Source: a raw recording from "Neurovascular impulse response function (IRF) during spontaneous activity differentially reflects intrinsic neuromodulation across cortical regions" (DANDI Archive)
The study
The authors use widefield imaging of dorsal cortex in awake, head-fixed mice to ask whether the coupling between spontaneous neuronal activity and haemodynamics depends on neuromodulation. Pupil, whisking and body movement track arousal.

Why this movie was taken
It is one of many resting-state recordings, with no stimulus, and was not chosen for what it shows. The mouse is a female Thy1-jRGECO1a animal with EEG electrodes and windows over both hemispheres, anterior up (the picture may be rotated or mirrored). Left: population neuronal calcium (jRGECO1a). Middle: norepinephrine (GRAB-NE). Right: total haemoglobin, i.e. blood volume. All show the same field; brighter is above and darker below each pixel's clip median. Single cells are not resolved; fluorescence is corrected for haemoglobin absorption, but vessel artefacts can remain; motion and bleaching are uncorrected. The excerpt is 54 s of a 10 Hz recording, 181 frames, 0.3 s apart; in the middle and right panels every other frame is interpolated. Scale not recorded. Separate traces: pupil about 34% of eye diameter at first, 53% by 8-10 s, 64% around 26-40 s, 43% at the end; body movement is highest at 6-8 s; whisking is mostly above its median from 6 s to about 52 s.

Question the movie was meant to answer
How do calcium, norepinephrine and blood volume vary over time and across cortex during spontaneous changes in arousal, and how do they relate?

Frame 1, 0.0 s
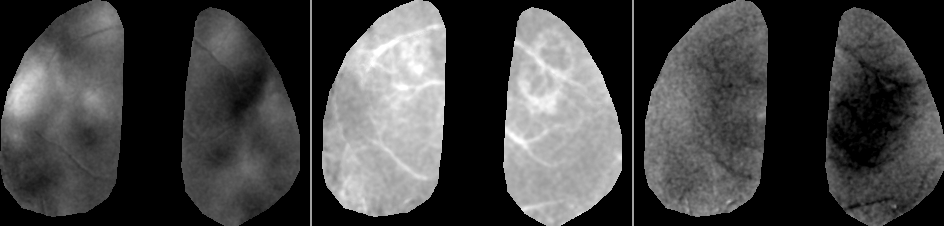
The dorsal cortex combines local excitatory circuits, a diffuse neuromodulatory input and a blood supply that serves both. Thy1-driven jRGECO1a reports summed calcium, and so activity, mainly in pyramidal neurons and their neuropil. GRAB-NE reports norepinephrine released by axons of the locus coeruleus, whose firing rises with arousal. Total haemoglobin follows vessel diameter: in other work, active neurons and astrocytes dilate arterioles within about one to two seconds, whereas norepinephrine can constrict them. The recording asks how these influences combine as arousal changes spontaneously.

The mouse begins quiet, with its pupil at about 34% of eye diameter. Its neurons are active in patches rather than globally: calcium is high in a lateral, probably somatosensory, area of one hemisphere, with a weaker medial focus, while the other hemisphere has no matching patch and is low in places. Blood volume is lowest in the centre of that second hemisphere and nearer its median in the first, so supply is also uneven. GRAB-NE sits above its median almost everywhere, which is unexpected with a small pupil. It could reflect earlier release, but uncorrected bleaching would also raise early values, and the bright vessels suggest residual haemoglobin artefact, so I would not yet infer high norepinephrine.

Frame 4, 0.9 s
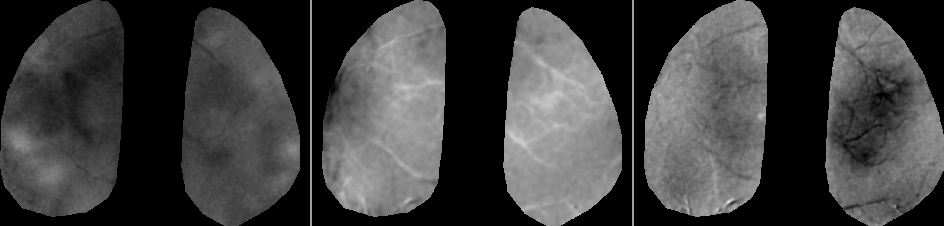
The quiet cortex is moving activity from region to region within fractions of a second, as slow waves do in low-arousal cortex. The lateral calcium patch in the first hemisphere spreads medially by 0.3 s and has collapsed by 0.6 s; neurons there and medially then sit near or below their median, probably a synchronised silent phase, while posterior-lateral neurons become active. The other hemisphere gains a lateral patch at 0.3 s that also fades, so the apparent asymmetry at the start was partly timing. Callosal or shared thalamic input could link the two sides.

Blood volume rises modestly in both hemispheres as calcium falls, and the depleted centre of the second begins to refill but remains its emptiest part. Dilation lagging earlier neuronal activity could do this, but the rise is shared by nearly all regions, including those with little calcium, so a systemic or arousal-linked change is also possible.

GRAB-NE declines widely, most at the lateral edge of the first hemisphere. Bleaching alone is unlikely to do this so quickly; norepinephrine clearance or imperfect haemoglobin correction could.

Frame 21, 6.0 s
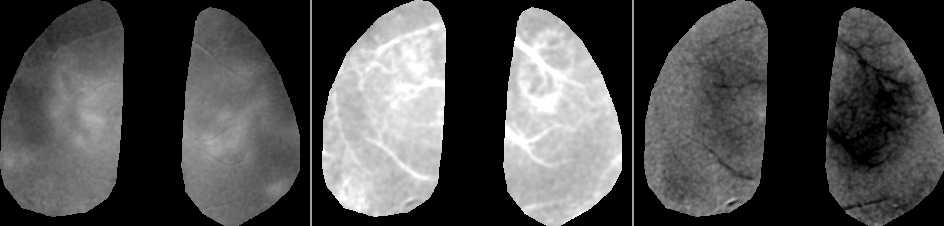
The mouse is shifting from quiet rest into arousal, and its cortex changes from patchy to broadly shared activity. Until 5.1 s, calcium foci still come and go within about a second, while neurons in a posterior-lateral, perhaps visual, area of the first hemisphere are repeatedly well below their median from 2.4 to 5.1 s. By 6.0 s that area has recovered and medial neurons in both hemispheres are active together, as movement and whisking increase. They probably include limb and trunk sensorimotor cortex, driven by motor commands and sensory feedback.

Blood volume peaks briefly at 1.2 s, then the second hemisphere's centre empties again by 3.0 s, so its refilling was transient. It partly recovers by 4.2 to 4.8 s and dips again by 6.0 s, and so has not followed calcium upward. Dilation may simply lag; early noradrenergic constriction is possible.

GRAB-NE mirrors these swings: it is lowest at 1.2 s, above its median by 2.4 to 3.0 s, and about 2.5% above it in both hemispheres by 6.0 s, including between vessels. The last rise fits a locus coeruleus burst reaching the whole cortex, but its repeated mirroring of haemoglobin means residual absorption may contribute.

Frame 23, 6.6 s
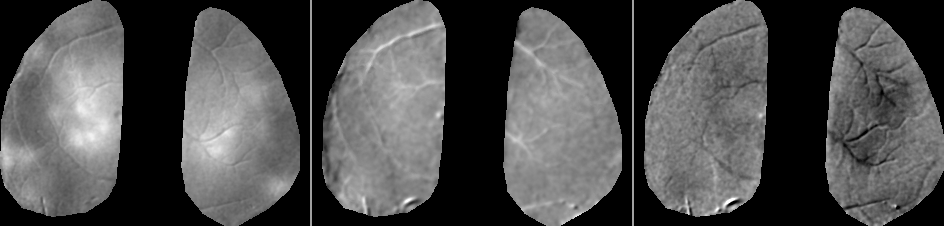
The mouse's movement is now accompanied by strong, bilateral cortical activation. From 6.0 to 6.6 s calcium climbs in the medial, probably limb and trunk sensorimotor, areas of both hemispheres. Smaller posterior-lateral foci on both sides brighten by 6.3 s and persist, while much of the lateral cortex between these regions of the first hemisphere stays lower. Activation is therefore shared between hemispheres but regionally selective, as expected if motor commands and body feedback add to a general arousal drive.

Blood volume partly recovers in the depleted centre of the second hemisphere, by about 1.4 µM, though its large vessels stay low. The gain is largest in the medial and central cortex where calcium is climbing, so arterioles may be starting to dilate.

GRAB-NE falls by about 3% to just below its median almost everywhere within 0.6 s. That is faster than norepinephrine clearance and sensor unbinding would readily explain, and it occurs as haemoglobin rises. A locus coeruleus burst at 6.0 s is therefore an insecure reading: imperfect haemoglobin correction may have contributed much of that signal.

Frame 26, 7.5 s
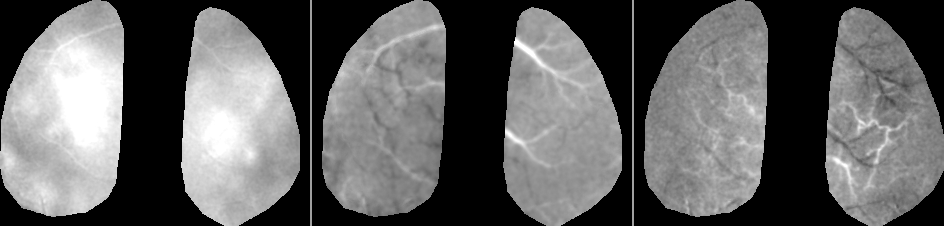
The mouse's cortex has gone from regional to near-global activation, and its arterioles are now visibly responding. During vigorous movement, medial neurons of the first hemisphere recruit an anterolateral band by 6.9 s, then become strongly active together by 7.2 s; the second hemisphere's medial focus also expands. Lateral cortex joins by 7.5 s, consistent with arousal and sensory feedback, probably including whisking, adding to motor drive.

Fine branching vessels, probably pial arterioles, gain haemoglobin over their surroundings in both hemispheres by 7.2 s, more vividly in the second. Larger vessels, probably veins, stay low. Arterioles thus dilate roughly a second after medial calcium began rising, before veins fill; in other awake mice blood volume lags neuronal firing by about 1.2 s at rest (PMC7758068). This shows no dominant constriction here.

GRAB-NE rebounds by about 2% at 7.2 s while blood volume also edges up, which residual absorption alone would not predict; norepinephrine release with the movement is possible. It then falls, and dark branches in the first hemisphere resemble its filling arterioles, so absorption probably contributes to that fall, which need not mean less norepinephrine.

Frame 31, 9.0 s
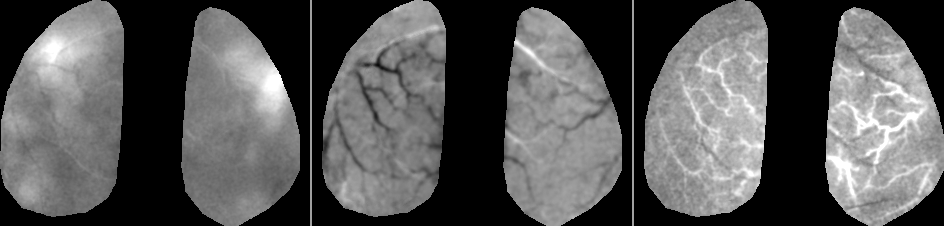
The cortex narrows from near-global activation towards two anterolateral foci as body movement eases, while its arterioles keep filling. Medial calcium declines stepwise on both sides, from about 10% above its median at 7.5 s to 5% at 8.4 s and 2% at 9.0 s, so most neurons are quietening but have not yet fallen below their median. Paired anterolateral areas, probably whisker or orofacial sensorimotor cortex, stay active, fitting continued whisking as limb and trunk drive subsides. Posterior-lateral foci peak near 7.8 s, then weaken.

Blood volume rises as calcium falls: pial arterioles brighten along more branches in both hemispheres, and tissue between them fills. This outlasting response is expected if vasodilator signals and vessel relaxation lag neuronal activity, though arousal may add to it.

GRAB-NE darkens along these same arterioles, strengthening the case for residual haemoglobin absorption. Tissue between vessels dips at 7.8 s, largely recovers at 8.4 s and dims again by 9.0 s, so norepinephrine release remains uncertain despite the dilated pupil.

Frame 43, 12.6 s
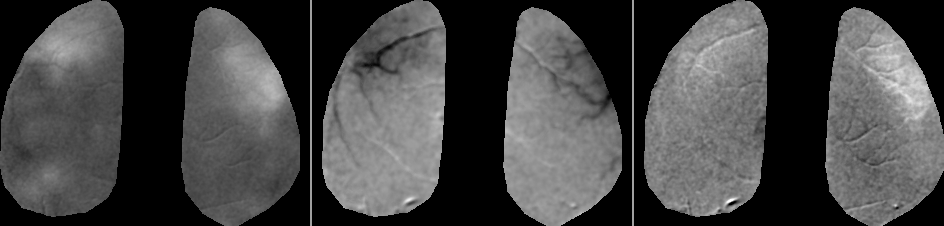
The cortex returns most of its blood volume towards baseline but keeps supply raised where activity persists. Blood volume peaks near 9.6 s, about two seconds after the near-global calcium peak, then drains first from posterior and medial arterioles and from the tissue between them, which are near baseline by about 12.0 s. Arterioles near the second hemisphere's anterolateral calcium focus peak slightly later, near 10.2 s, and have lost only about half of their gain by 12.6 s. Continued local activity, probably related to whisking, may sustain their dilation, while vessels elsewhere relax back as vasodilator signals fade. Coupling is not identical on both sides: the first hemisphere's paired focus also persists, yet its arterioles empty further.

GRAB-NE dips in tissue and vessels at 9.6 to 10.2 s, then recovers posteriorly and medially as haemoglobin leaves, remaining dark along the anterolateral arterioles. This mirror image favours residual absorption. The widening pupil is compatible with rising norepinephrine, which could help constriction, but these frames cannot separate the two.

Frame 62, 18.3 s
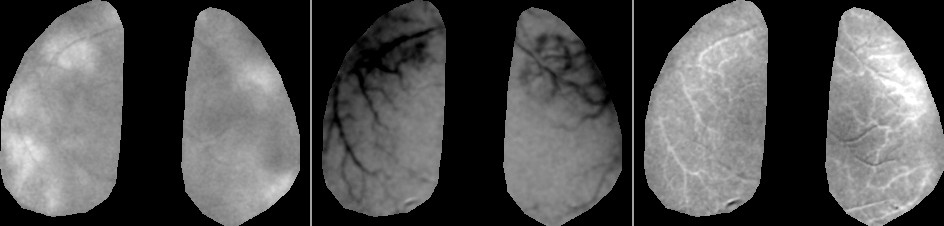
The cortex fires lateral pulses that build to a strong burst, and its arterioles respond within about a second. Anterolateral neurons of both hemispheres stay active, flaring along the lateral margins around 14.4, 15.0, 16.2 and 16.8 s with brief quieter gaps between. At 17.4 s the first hemisphere's lateral cortex, probably including whisker somatosensory areas, is intensely active, about 10% above its median, with a weaker lateral response in the second. Whisking averages its highest value of the clip from 16 to 18 s and could drive this, with asymmetric input favouring one side. Activity drops at 17.7 s and rebounds at 18.0 s, leaving posterior-lateral patches and calcium higher than at 12.6 s across most of the cortex.

Blood volume changes little in the first hemisphere until 17.4 s; by 18.3 s its lateral arterioles fill far posteriorly and the surrounding tissue brightens, as in neurovascular coupling. The second hemisphere's anterolateral supply stays raised throughout, and its posterior branches now fill too.

GRAB-NE darkens along these same arterioles and dims between them, again suggesting residual absorption. However, it was already darker anteriorly in the first hemisphere while haemoglobin there was modest, so the mirror image is not exact.

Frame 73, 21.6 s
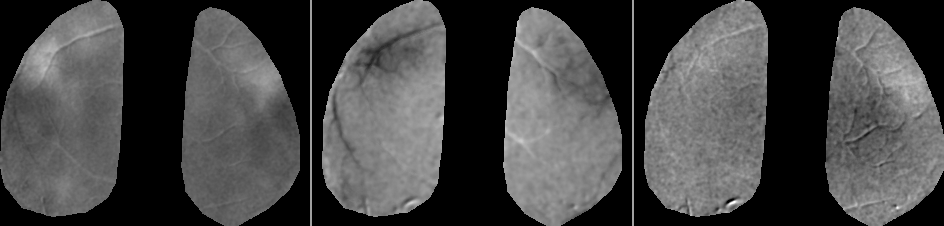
The cortex fires a second, broader burst, and its blood supply rises again before collapsing. By 19.5 s lateral neurons of the first hemisphere are intensely active, with the second hemisphere's anterolateral focus and much of the remaining cortex joining. Lateral calcium drops sharply by 19.8 s; anterior areas fall below their median by 20.4 s and most of the cortex by 20.7 s, posterior neurons last. Paired anterolateral foci return by 21.6 s. Whisking falls over these seconds, so lost sensory or thalamic drive could cause this pause, as could synchronous inhibition; remaining whisking could re-excite the foci.

Blood volume is high at 18.6 to 19.2 s, dips at 19.8 s, then rises again at 20.4 to 21.0 s, one to one and a half seconds after the burst, as neurovascular coupling predicts. Much of this second rise is in tissue between vessels. Blood volume then falls in every region within 0.6 s, leaving mainly the second hemisphere's anterolateral supply raised at 21.6 s. The preceding quiet should lower demand, but so abrupt and widespread a fall suggests a systemic or arousal-linked influence as well.

GRAB-NE stays low through the second rise and recovers by 21.6 s as haemoglobin leaves. Rising norepinephrine is possible, but residual absorption would predict the same pairing.

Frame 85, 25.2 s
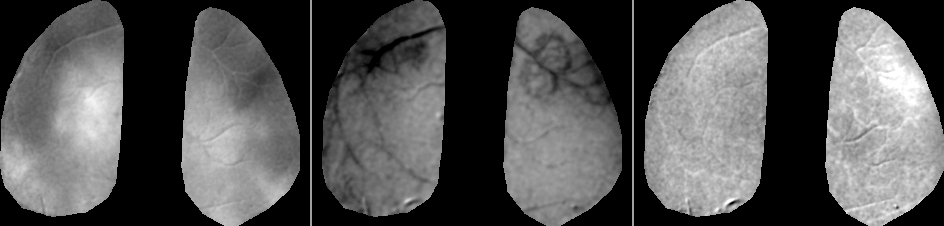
The cortex shifts from flickering lateral activity to a strong medial activation shared by both hemispheres. Until 24.0 s lateral neurons of the first hemisphere alternate between moderate activity and silence, with a brief, widespread low at 22.8 s. By 24.6 s medial areas and posterior-lateral foci on both sides are rising; by 25.2 s the first hemisphere's medial cortex is intensely active, the second's more weakly, while lateral cortex between stays low. This repeats the map seen at 6.0 to 6.6 s, so probable limb and trunk sensorimotor areas may again be receiving movement-related drive.

Blood volume stays raised anterolaterally in the second hemisphere, then increases across both hemispheres by 25.2 s. This is early for coupling to the medial burst and includes quiet lateral cortex, so a systemic circulatory change, shared arousal drive or tissue motion may contribute.

GRAB-NE dims as haemoglobin rises, with vessels darkening most, so residual absorption could hide any norepinephrine increase while the pupil nears its widest.

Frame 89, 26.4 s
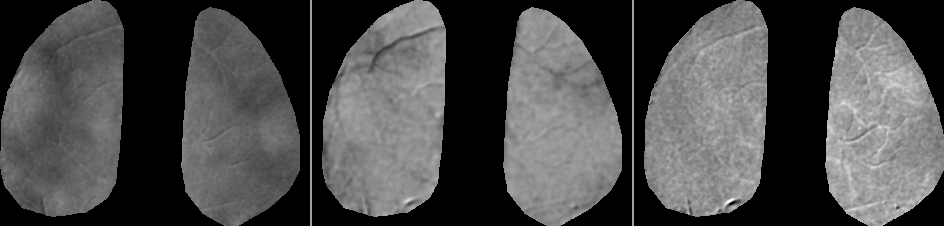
The cortex sustains its shared medial activation for about a second, then shuts it down, while blood volume withdraws laterally before medially. Medial neurons dip at 25.5 s, especially in the first hemisphere, are strongly active again on both sides at 25.8 s and shift their focus anteriorly by 26.1 s. By 26.4 s calcium is back near its median almost everywhere, with the previously quiet lateral cortex now relatively higher. Loss of movement-related drive, recruited inhibition or both could end the burst.

Blood volume redistributes: medial and posterior arterioles of the second hemisphere, already full at 25.2 s, hold their volume until 25.8 s and are only partly drained by 26.4 s. Anterolateral supply there falls by more than half over the same time. Medial tissue of the first hemisphere also holds until 25.8 s while its lateral tissue empties, but less vividly despite its stronger burst. Local demand can explain the medial persistence; the widespread rise at 25.2 s was transient and not simply local.

GRAB-NE rises by 26.4 s, including between vessels. Norepinephrine may be rising, but the strongest recovery, along anterolateral arterioles, tracks haemoglobin loss.

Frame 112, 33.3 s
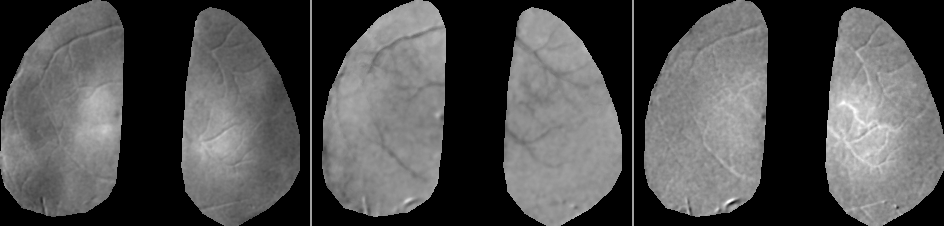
The cortex settles into recurring medial activity shared by both hemispheres, and its blood supply becomes concentrated there. Medial neurons reactivate by 27.6 s, are quieter at 28.8 s, then rebuild from 30.0 s. Small foci join in the first hemisphere by 30.9 s, and activity reaches its posterior cortex at 32.1 s before narrowing to paired medial areas by 33.3 s. Repeated movement-related or arousal drive could sustain this.

The second hemisphere's arterioles partly empty by about 28.2 s, then refill, strongest medially at 31.2 to 32.4 s. The first hemisphere's medial tissue and a posterior branch fill more weakly, despite strong calcium. Successive dilator signals probably summate, while lateral tissue in the second hemisphere loses volume by 33.3 s; lower local demand or noradrenergic constriction could contribute.

GRAB-NE stays slightly below its median until about 30.0 s, dims by 30.6 s, then rises by about 2% to above its median at 31.8 s and returns by 32.4 s. That single measured rise coincides with a brief haemoglobin dip of about 0.4 to 0.5 µM across both hemispheres, so it again mirrors blood volume. It is larger than the dip alone would suggest, so a brief norepinephrine pulse is possible but not established.

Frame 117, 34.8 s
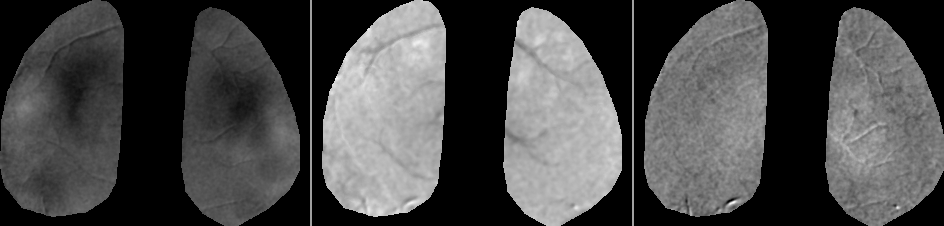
The cortex ends its shared medial activation and falls into a paired quiet phase, while its blood supply withdraws at once. Medial calcium fades between 33.3 and 33.9 s on both sides. A silent zone opens anteriorly in the first hemisphere, extends through its centre and gains a counterpart in the second; both are deepest at 34.8 s. Lateral neurons, probably in somatosensory cortex, stay relatively active on both sides. Body movement and whisking both average less from 34 to 36 s than in the seconds before, so lost movement-related drive could produce this bilateral pause, with or without recruited inhibition.

The second hemisphere's medial supply falls from about 1.8 µM at 33.0 s to 1.2 at 33.6 s and 0.3 at 34.8 s, leaving one posterior medial group partly full, and the first's weaker filling disappears. This begins as calcium collapses rather than about a second later, so fading demand alone may not explain it.

GRAB-NE climbs across both hemispheres from 33.6 to 34.8 s, strongly in anterior tissue of the first, where it gains about 1.5% while haemoglobin falls only slightly. That supports norepinephrine release, which could constrict arterioles, although residual absorption probably still adds to the rise.

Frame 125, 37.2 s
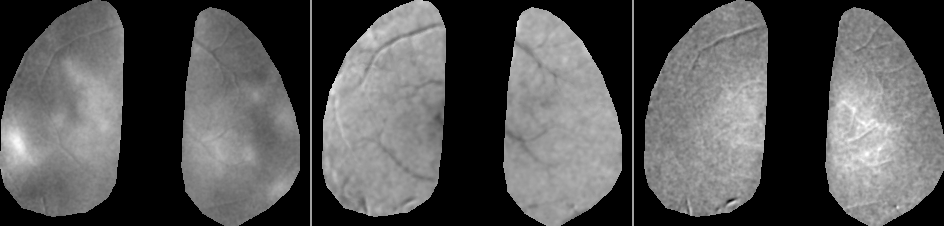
The cortex leaves its paired silent phase through a medial rebound, and its blood supply follows about a second later. Lateral neurons of the first hemisphere strengthen briefly at 35.1 s, then quieten as the silent zones begin filling. Medial foci emerge in both hemispheres by 36.0 s and become intense in the first by 36.9 s. By 37.2 s that burst weakens and extends anteriorly, while a posterior-lateral area fires strongly. Release from inhibition or renewed movement-related drive could start this sequence.

Blood volume first falls, lowest at 36.0 s and especially in the second hemisphere's centre. Medial tissue then fills on both sides by 36.9 to 37.2 s, including the first hemisphere, matching the medial calcium more closely than at 26.4 s.

GRAB-NE peaks anteriorly at 36.0 s, then dims, most in the first hemisphere's filling medial tissue. Norepinephrine-driven constriction could explain the trough, but it rests on one measured sample, and residual absorption probably deepens the later dimming.

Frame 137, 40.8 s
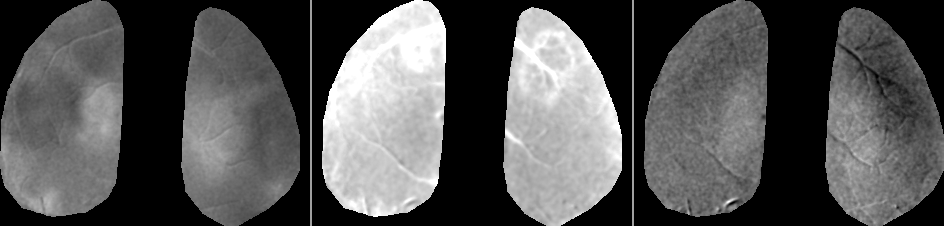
The cortex keeps re-exciting its paired medial areas, and their blood supply stays mostly raised while anterior supply falls. Calcium drops by 37.8 s, rebuilds medially by 38.4 s and again at 39.0 s, with a focus lateral to it in the first hemisphere. It becomes strongest and most widespread at 39.6 s, with several foci in the first hemisphere and posterior cortex joining on both sides, then collapses at 40.2 s, especially in the second hemisphere's lateral cortex, and returns medially by 40.8 s. Recurrent excitation ended by inhibition, or pulsed arousal or movement drive, could produce this cycle.

Medial tissue dips at 38.4 s but otherwise holds extra volume through these brief silences, probably because slow dilation sums successive bursts. At 40.8 s volume drops abruptly in both hemispheres, most in the second, whose centre loses about 1.4 µM and whose anterolateral tissue ends lowest.

GRAB-NE fluctuates, then rises by about 3% everywhere at 40.8 s, most anteriorly. The rise is larger in the first hemisphere although haemoglobin loss is larger in the second, so absorption alone fits poorly unless sensor expression differs. Norepinephrine release is possible during this movement, but constriction would normally lag release, and the simultaneous haemoglobin loss leaves an optical contribution likely.

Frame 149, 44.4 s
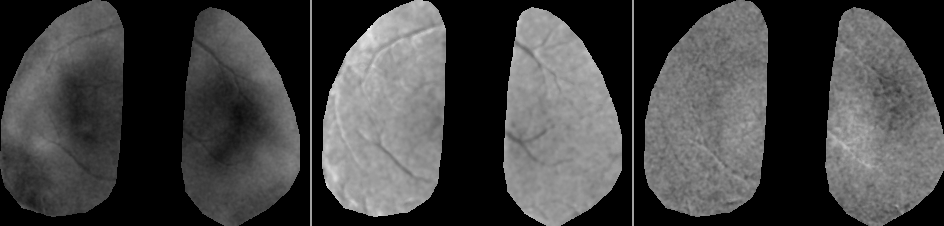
The cortex gives up its repeating medial activation and drops into paired medial silence with alternating lateral activity, resembling the patchy quiet state at the start. Medial neurons are modestly active at 41.4 s and join a broad rise at 42.0 s, then collapse on both sides by 42.6 s. Lateral foci in both hemispheres, probably somatosensory, stand out at 43.2 s, fade by 43.8 s and partly return as the centres deepen at 44.4 s. Body movement averages 5.9 mV from 40 to 42 s and 2.5 mV in the next two seconds, so lost movement-related drive and waning arousal could both favour this, although whisking continues.

The second hemisphere's medial supply stays raised until about 42.6 s, then drains, leaving a posterior-medial remnant. This lag fits dilation outlasting activity.

The 40.8 s haemoglobin loss largely reverses within 0.6 s, too fast for ordinary constriction, and about half of the GRAB-NE surge goes with it. GRAB-NE stays above its median, however, and peaks again at 43.2 s, nearly as high, before returning close to median at 44.4 s. A sustained elevation is compatible with norepinephrine, but both peaks and the final fall mirror haemoglobin, so imperfect correction may contribute.

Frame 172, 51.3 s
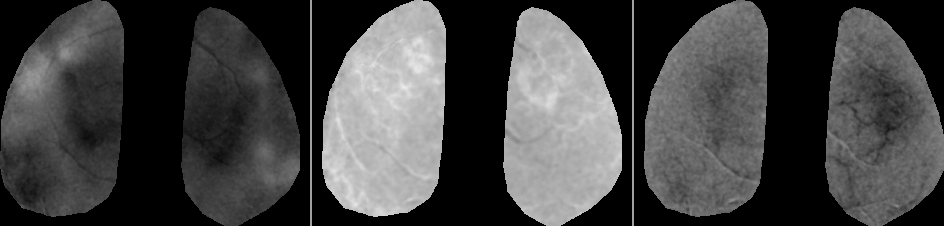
The cortex stays in a patchy, lower-arousal pattern, and its blood volume settles below its median while GRAB-NE is mostly raised. Medial neurons remain mostly low on both sides, most deeply at 46.2 s, when broad central silence flanks a strong lateral focus in the second hemisphere. Lateral foci change between samples: the first hemisphere's lateral cortex is active at 48.0 s, flattens by 48.9 s and strengthens anterolaterally by 51.3 s. Its posterior-lateral area is repeatedly quiet. This supports the return towards the opening state, as the pupil narrows.

Blood volume is below median nearly everywhere and lowest in the second hemisphere's centre, where it fluctuates by about half a micromolar and deepens to about -1.1 µM by 51.0 s. Weak medial activity and little movement should lower demand, so reduced dilation fits; noradrenergic constriction could add to it.

GRAB-NE climbs after 44.4 s and stays above its median, with brief falls at 47.4 and 51.0 s. It is highest in the first hemisphere's anterior cortex, at about 2 to 3%, with bright anterior-medial patches and fine vessels on both sides. Raised norepinephrine with a narrowing pupil would be unexpected, and low haemoglobin predicts residual brightening, so its cause stays open.

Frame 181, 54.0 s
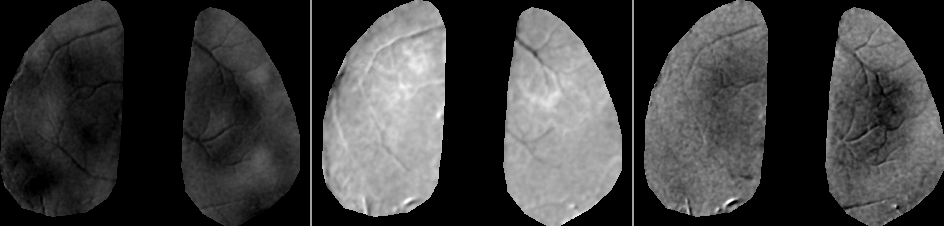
The cortex shows an alternating lateral burst followed by a deep bilateral silent phase, as expected when arousal wanes. The first hemisphere's anterolateral neurons are active at 51.6 s and its lateral neurons at 51.9 s; the second's lateral neurons, probably somatosensory, peak at 52.2 s. By 52.8 s nearly all neurons are well below their median, most deeply in anterior and central cortex, while the second's lateral focus fades more slowly. Anterolateral activity partly returns at 53.4 s but does not last: by 54.0 s calcium is about 3 to 4% below its median almost everywhere, perhaps because synchronised inhibition or lost thalamic drive persists.

Blood volume falls in every region by 52.2 s, most in the second hemisphere's centre, which stays depleted at about -1.4 µM. Lateral tissue on both sides then partly recovers, most in the second's anterolateral cortex, fitting coupling to the lateral bursts.

GRAB-NE is raised until 52.8 s, most in the first hemisphere's anterior cortex, then falls closer to its median. High GRAB-NE with a depleted centre at both ends weakens bleaching as the explanation for the opening values. Norepinephrine-driven constriction is possible, but residual absorption would give the same pairing.

